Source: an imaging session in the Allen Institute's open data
# Somatostatin cells that signal eye movements and running until a picture interrupts them

Two neighbouring inhibitory neurons in this mouse's lateral visual area fired a large burst almost every time its eye jumped, even when the screen was blank. Three others, in primary visual cortex, followed its running speed. Flashed pictures briefly suppressed all five, and could postpone the eye-movement burst. A film nearly abolished both movement signals.

These cells were a minority among neurons carrying the same genetic label, somatostatin (Sst). The majority were quiet on a blank screen and driven by pictures, and they had a peculiarity too: they responded least to a picture when it had just replaced another. In this piece of cortex, Sst inhibition seems to come from two sources that largely take turns. One reports the animal's own movements when there is little to see. The other reports what is on the screen, most strongly once it has been repeated.

## The cells and the experiment

Sst neurons are known to collect excitation from nearby pyramidal cells and to return inhibition, mostly onto their dendrites. They also inhibit, and are inhibited by, the interneurons that express vasoactive intestinal peptide (VIP). When Sst cells fall quiet, pyramidal dendrites are thought to become more open to input.

This Allen Institute session followed 52 Sst-labelled cells in one four-month-old male mouse for 75 minutes, using the calcium indicator GCaMP6f. Thirty lay in primary visual cortex (V1), at nominal depths of 83 to 350 µm. Twenty-two lay in the lateral visual area (LM), at 167 and 283 µm. Many dimmer cells in the same fields went unmeasured. Activity is given as the percentage rise in fluorescence above rest, an indirect measure of firing. Some cells slowly doubled or halved in resting brightness, probably as the focus drifted, so comparisons between the start and end of the session are uncertain.

The mouse was head-fixed and free to run. For an hour, one of eight natural pictures flashed for a quarter of a second, with half a second of grey between flashes. The picture repeated and then changed, and a lick at the change earned water. The hour held 339 changes and 185 omitted flashes. Five minutes of grey came before and after, followed by ten repeats of a 30-second film. This was the mouse's third session with these pictures, so they were no longer new but far less practised than its training set.

After five free rewards, the mouse caught 15 of the next 20 changes. Six minutes in, it stopped working, and it caught none of the remaining 314. It went on running, increasingly in short bouts separated by rests. What follows therefore describes an awake, moving animal that was mostly ignoring its task.

Pictures excited 44 cells, called picture cells here. Their fluorescence began to rise about 0.1 s after a flash appeared and peaked near 0.28 s. On average, pictures suppressed seven cells, six of them strongly, and left one unaffected.

## Two LM cells burst with each eye movement

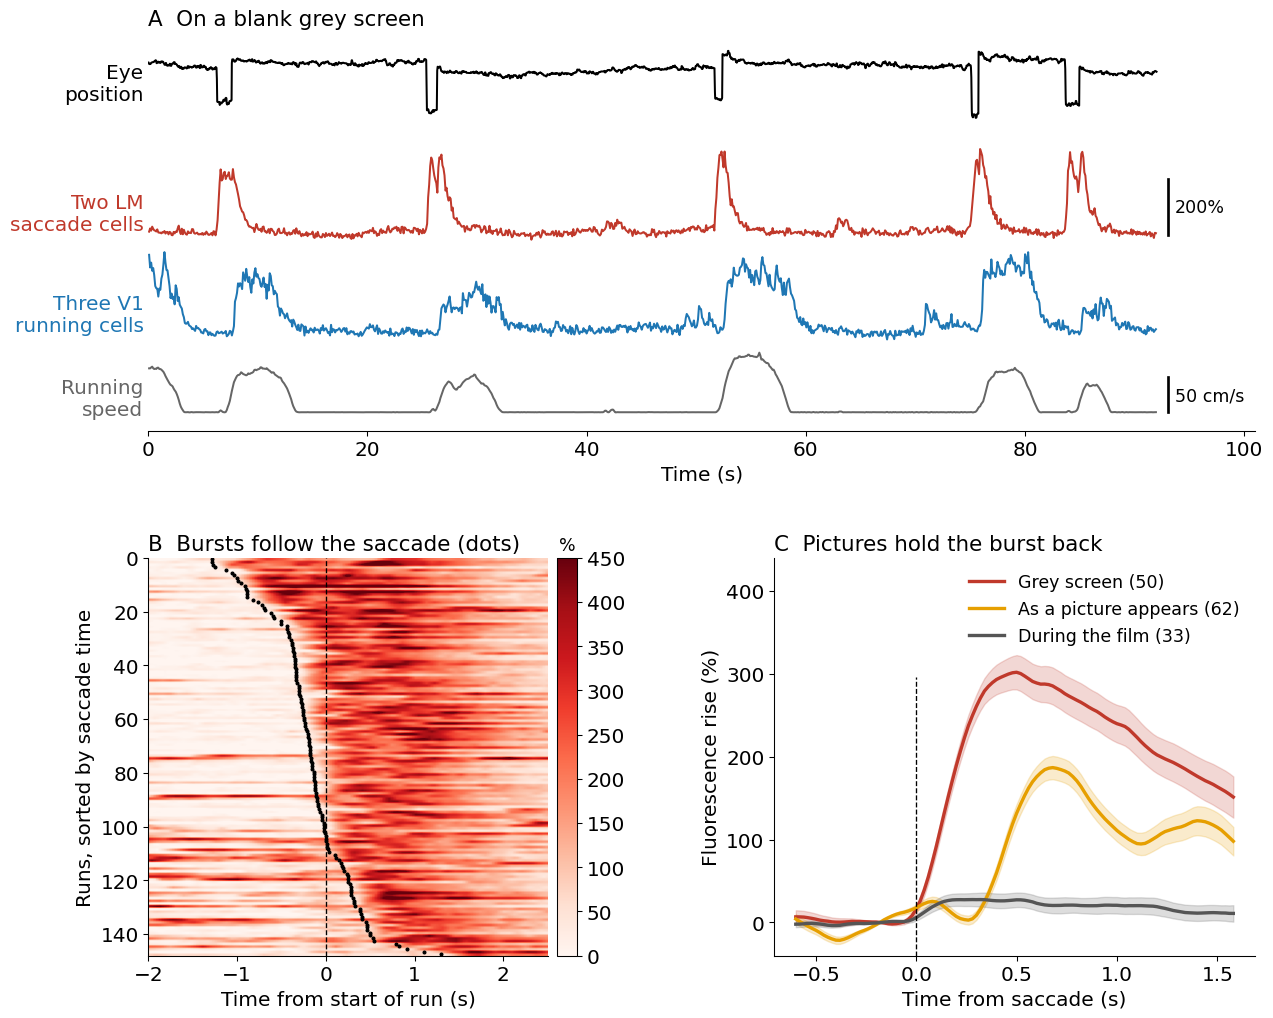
The two cells lay near each other at 283 µm. At first sight they seem to anticipate running, because their activity was already halfway to its peak when the wheel began to turn. But this mouse almost always made a saccade, a rapid eye movement, as it set off. A saccade fell within 1.5 s of 148 of its 150 starts, typically 0.17 s ahead of the wheel (panel A).

The cells were following the eye. From run to run, the timing of the burst tracked the timing of the saccade (rank correlation about 0.8; panel B). The pair responded to 92% of 480 well-separated saccades outside the film. That included 97% of those made with the wheel still and 88% of those made in the middle of a run. Conversely, 96% of the pair's large bursts came just after a saccade, against 18% expected by chance. On the grey screen the burst began within 0.1 s of the eye movement, reached half height in under 0.2 s and peaked at about 300%. Both horizontal directions worked, one about twice as well as the other.

Brain movement does not explain the bursts. Jolts of the tissue without a saccade produced none, and the surrounding tissue brightened only about an eighth as much as the cells. Nor is this one cell seen twice, since only one of the two responded strongly to the film. Weaker saccade signals were commoner in LM than in V1 (12 of 22 cells against 4 of 30, counting the pair). Only two other cells rose by more than 20%, however, and some of the smallest signals may be stray light from active neighbours.

Mouse V1 is known to receive a non-visual saccade signal from the pulvinar nucleus of the thalamus (Miura and Scanziani, 2022). A similar input to LM could drive these cells, which might then damp local dendrites just after each shift of gaze. That is a guess. The pulvinar signal begins slightly before the eye moves, a lead too brief for this imaging to confirm or exclude. The edge of the screen sweeping across the retina remains a possible trigger, as does a face movement accompanying the saccade.

## Pictures hold the saccade burst back

If the bursts simply reported image motion on the retina, a detailed scene should strengthen them. It did the reverse (panel C above). During the film, the average rise after a saccade was 28%, compared with 159% in the grey period just before, although the saccades were of similar size. The cells had not faded, since one of them still gave a rise of about 600% to its preferred moment of the film.

The flashed pictures showed how fast this suppression acts. A quarter of a second after a saccade made in the grey gap, the pair had risen by 237%. After a saccade made just as a picture appeared, it had risen by only 15%. The burst then emerged once the picture had gone, reaching half height at 0.46 s instead of 0.16 s, and about two thirds of its usual size. The delayed burst also occurred when no second saccade followed.

The drive that a saccade sets off therefore seems to outlast the eye movement by several tenths of a second, and something recruited by the picture keeps the cells from expressing it. Local inhibition is the likeliest cause, although a pause in the cells' excitatory input would look the same. Whatever these two cells do to their targets after a saccade, they do it mainly when the view is featureless.

## Three V1 cells follow running and fill the gaps between pictures

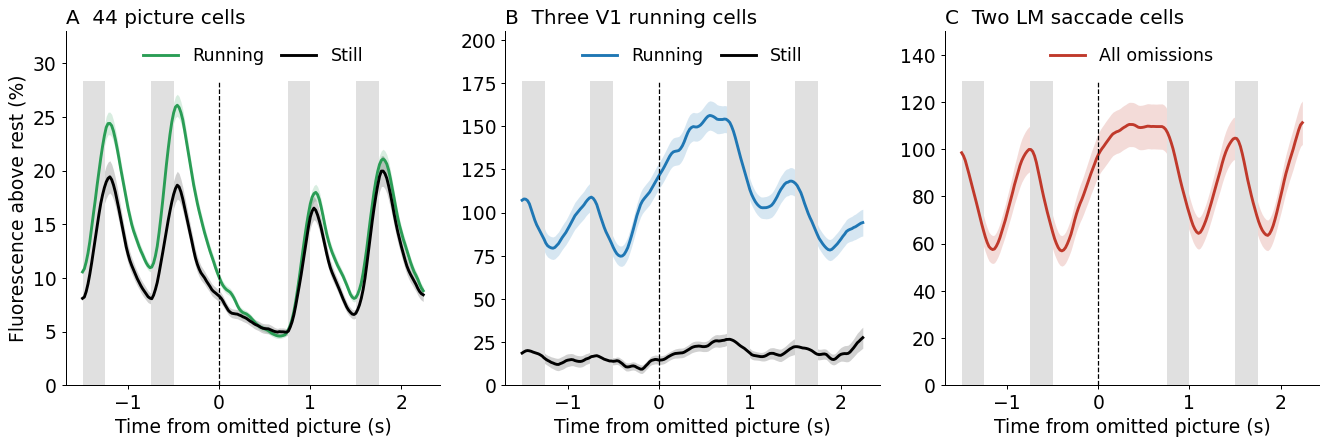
Grey bars in this figure mark pictures, and the dashed line marks an omitted one. The picture cells rose with every flash and sank through the omission (panel A). Only one of the 44 increased its activity then. The six strongly suppressed cells moved in the opposite phase. The average flash cut their activity above rest by 21 to 51%, they recovered during the gap, and all six rose further or stayed high when a flash was omitted (panels B and C).

Two of the six were the saccade cells. Three more, all in V1, were running cells. Although two lay at 350 µm and one at 83 µm, they rose and fell together. In the closing grey period their mean activity correlated with speed at 0.88, and pupil size added almost nothing once speed was known. The link was much weaker in the opening grey period (0.38), when the mouse hardly stopped. They began to rise about 0.4 s after the wheel moved, so they report a run that is already under way. They averaged 137% during running in the closing grey period, 15% at rest and only 23% during running in the film. Vision did not only suppress them, however. One of the eight pictures excited both deep cells, and parts of the film drove one of them to about 280%. The sixth cell, also in V1, was very active in the opening grey period and almost silent in the closing one, by which time it may have drifted partly out of focus.

The running cells' response to omissions depended on movement. While the mouse ran, they reached 154% during an omission, compared with 93% at the same point in an ordinary cycle. At rest the figures were 25% and 13%. The simplest reading is that running supplies a steady drive and each picture interrupts it, so that an omission merely lets the drive through. But the flashes changed when these cells were active without lowering their average. During running they averaged 142% in the last ten minutes of pictures, as much as on the grey that followed. Late in the session, omissions during running took them to 215%, well above that level. A rebound from inhibition or a true expectation signal could supply the excess.

Suppression by pictures and ramping through omissions are known features of VIP cells viewing familiar pictures in this task (Garrett and colleagues, 2020). Here they appear in about one in nine measured cells of the class that usually opposes VIP cells. These may be a distinct Sst subtype. They may also be mislabelled, because this mouse line marks some fast-spiking interneurons, roughly 3 to 10% of labelled cells depending on area and layer (Hu and colleagues, 2013).

## Picture cells respond least when the picture changes

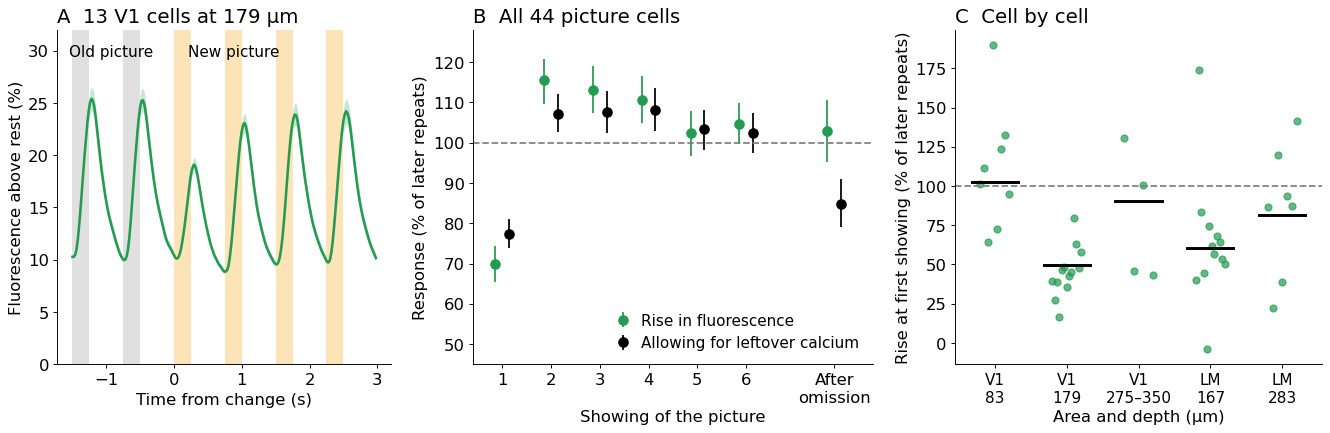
Most visual neurons respond best to a fresh stimulus and then adapt. The picture cells gave only 69% of their usual rise to the first showing after a change (95% interval 64 to 73%), where usual means later repeats of the same picture. Allowing for calcium still fading from the previous flash, the first showing evoked 77% and the second 107%, so one repeat restored the response (panel B). Twenty-seven of the 44 cells were reliably weaker on the first showing, and two were stronger.

The dip varied with depth (panel C). All 13 picture cells at 179 µm in V1 showed it, together giving 49% of their usual rise (panel A). LM cells at 167 µm gave 60%. The deeper cells gave 80 to 90%, and the eight shallowest V1 cells together showed no dip, at 101%. Each depth is a single small field, so this pattern needs confirming in other mice.

The dip needed neither reward nor licking, since it persisted after the mouse quit. It was present at rest (80%), deeper during running (64%) and still there when the eye did not move (72%). The diffuse glow around the cells did not share it, although correcting for that glow enlarges it somewhat.

A pause weakened the response too. After an omission the returning picture evoked an ordinary-looking rise, but only 85% of the usual response once leftover calcium is allowed for. Such calcium could also inflate the indicator's response to a repeat, yet it is unlikely to explain the whole dip. In 30 of 35 well-driven cells, a preferred picture evoked more after an omission than after an ineffective picture, from similar starting levels (typically about 80% of usual against 50%). Part of the advantage of repetition thus survives 1.25 s of grey.

Two mechanisms fit. Excitatory synapses onto Sst cells are known to strengthen with repeated use, and a different picture would arrive through synapses that have not been primed. Alternatively, the change may briefly excite VIP cells, which then inhibit Sst cells. The deeper dip during running, when VIP cells are known to be more active, would suit the second, but it was clear only in the two fields near 170 µm. Sst cells are also known to respond more to gratings made familiar over days (Hayden and colleagues, 2021), and this session shows a preference in the same direction after one repeat. Either mechanism would give pyramidal dendrites a moment of reduced inhibition just when the scene changes.

## Running amplifies the picture cells without driving them

Picture responses were 1.48 times larger during running than at rest (interval 1.40 to 1.55), and 34 of the 44 cells shifted in that direction. The gain remained when pupil size or eye position was matched. In a resting mouse, a wide pupil brought no gain over a narrow one (0.97). Movement itself, or something closely tied to it, mattered more than the arousal visible in the pupil.

On the grey screen, running raised the median picture cell by less than 1%. Running therefore acted differently on the two groups. It drove the three running cells with nothing on the screen, whereas it scaled a visual input in the picture cells, probably by strengthening the pyramidal activity that feeds them. Earlier work found the same enhancement for large stimuli, but also found that running raised most Sst cells on a grey screen (Dipoppa and colleagues, 2018). Here that effect was concentrated in a few cells, although small changes in firing could have gone unseen.

Giving up the task mattered less. Comparing running periods only, responses while the mouse was working were 1.13 times those just afterwards, a difference within the noise. Fifteen successful trials are too few to show whether these cells foretell a lick.

## Picture cells are selective, and a film drives them harder

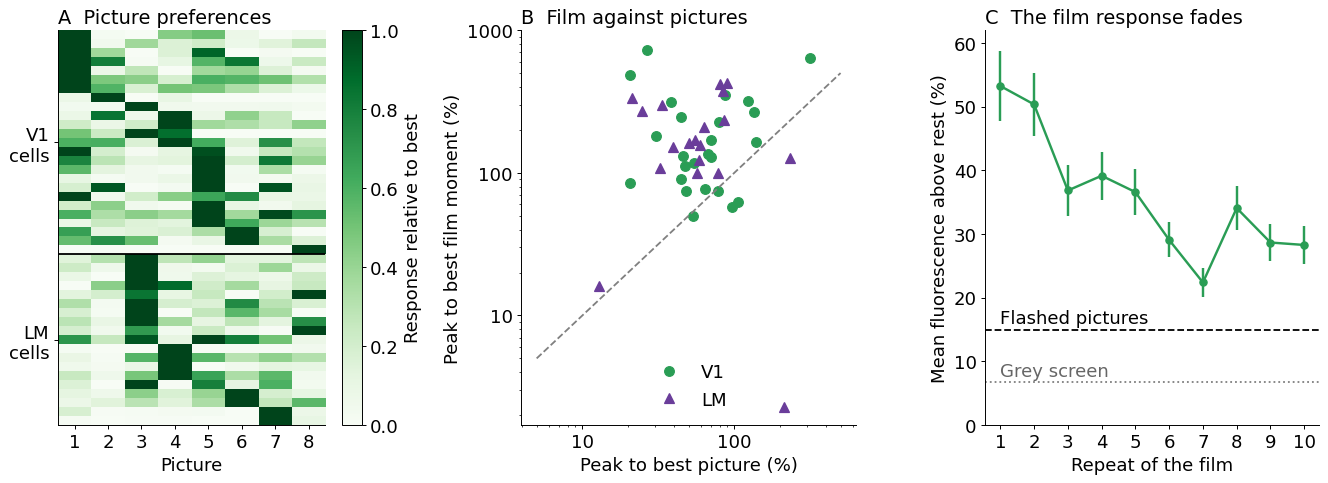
Pooling many pyramidal inputs might be expected to make Sst cells respond to everything. Yet the median cell gave more than half its best response to only two of the eight pictures, and 16 cells did so to just one (panel A). Three cells near 280 µm were extreme, with a second-best response no more than about a tenth of the best. Preferences were stable between separate sets of trials (median correlation 0.97). Together, the 44 cells identified the picture on 96% of single held-out flashes, where chance is 12.5%.

Neighbours tended to agree. Sixteen of the 25 V1 picture cells preferred one of two pictures, while 10 of the 19 in LM preferred a third. Cells in one field probably look at the same part of the scene and draw on overlapping pyramidal cells, so this need not mean that the two areas differ in function.

The flashes used only a small part of the cells' range. The best moment of the film beat the best picture in 38 of the 44 cells, by a median factor of 2.6 across the group (panel B). Much of that advantage reflects the film's wider choice of scenes, since the best of eight random moments won by only about 1.5. One deep V1 cell reached 27% for its best picture and over 700% for the film. One LM cell went the other way, with 211% for a single picture and nothing for the film. Sustained, moving input should suit synapses that strengthen with use, although it also gives calcium longer to accumulate.

Repetition did not always strengthen these cells. Mean activity fell from 53% on the first pass of the film to 28% on the tenth (panel C), and 41 of the 44 cells declined. The mouse also ran less as the film went on, but a fall of about a quarter between early and late passes remained within running periods and within rests. The boost from repeating a picture within a second is thus separate from a slower decline over minutes, which may reflect adaptation in the cells' inputs or waning arousal.

## Some cells come alive when the pictures stop

The one cell that ignored the pictures, a shallow V1 neuron, also had no clear response to the film. It was not dead. It produced 11 large transients in the session, seven of them in the five minutes of grey after the pictures ended.

In the same period, an LM cell that barely responded to pictures, though strongly to the film, produced 29 bursts. Twenty-eight came while the mouse was still, a state that filled 71% of that period. That was about six bursts a minute, against about one a minute in the last quarter of an hour of pictures, when the mouse rested just as much. Several LM neighbours and, weakly, two V1 cells tended to join in. These events may reflect spontaneous waves of pyramidal activity during quiet rest. If so, a blank screen does not leave the cortex without Sst inhibition. It comes from one small set of cells when the eye moves, from another when the legs move, and from a third when the animal is still.

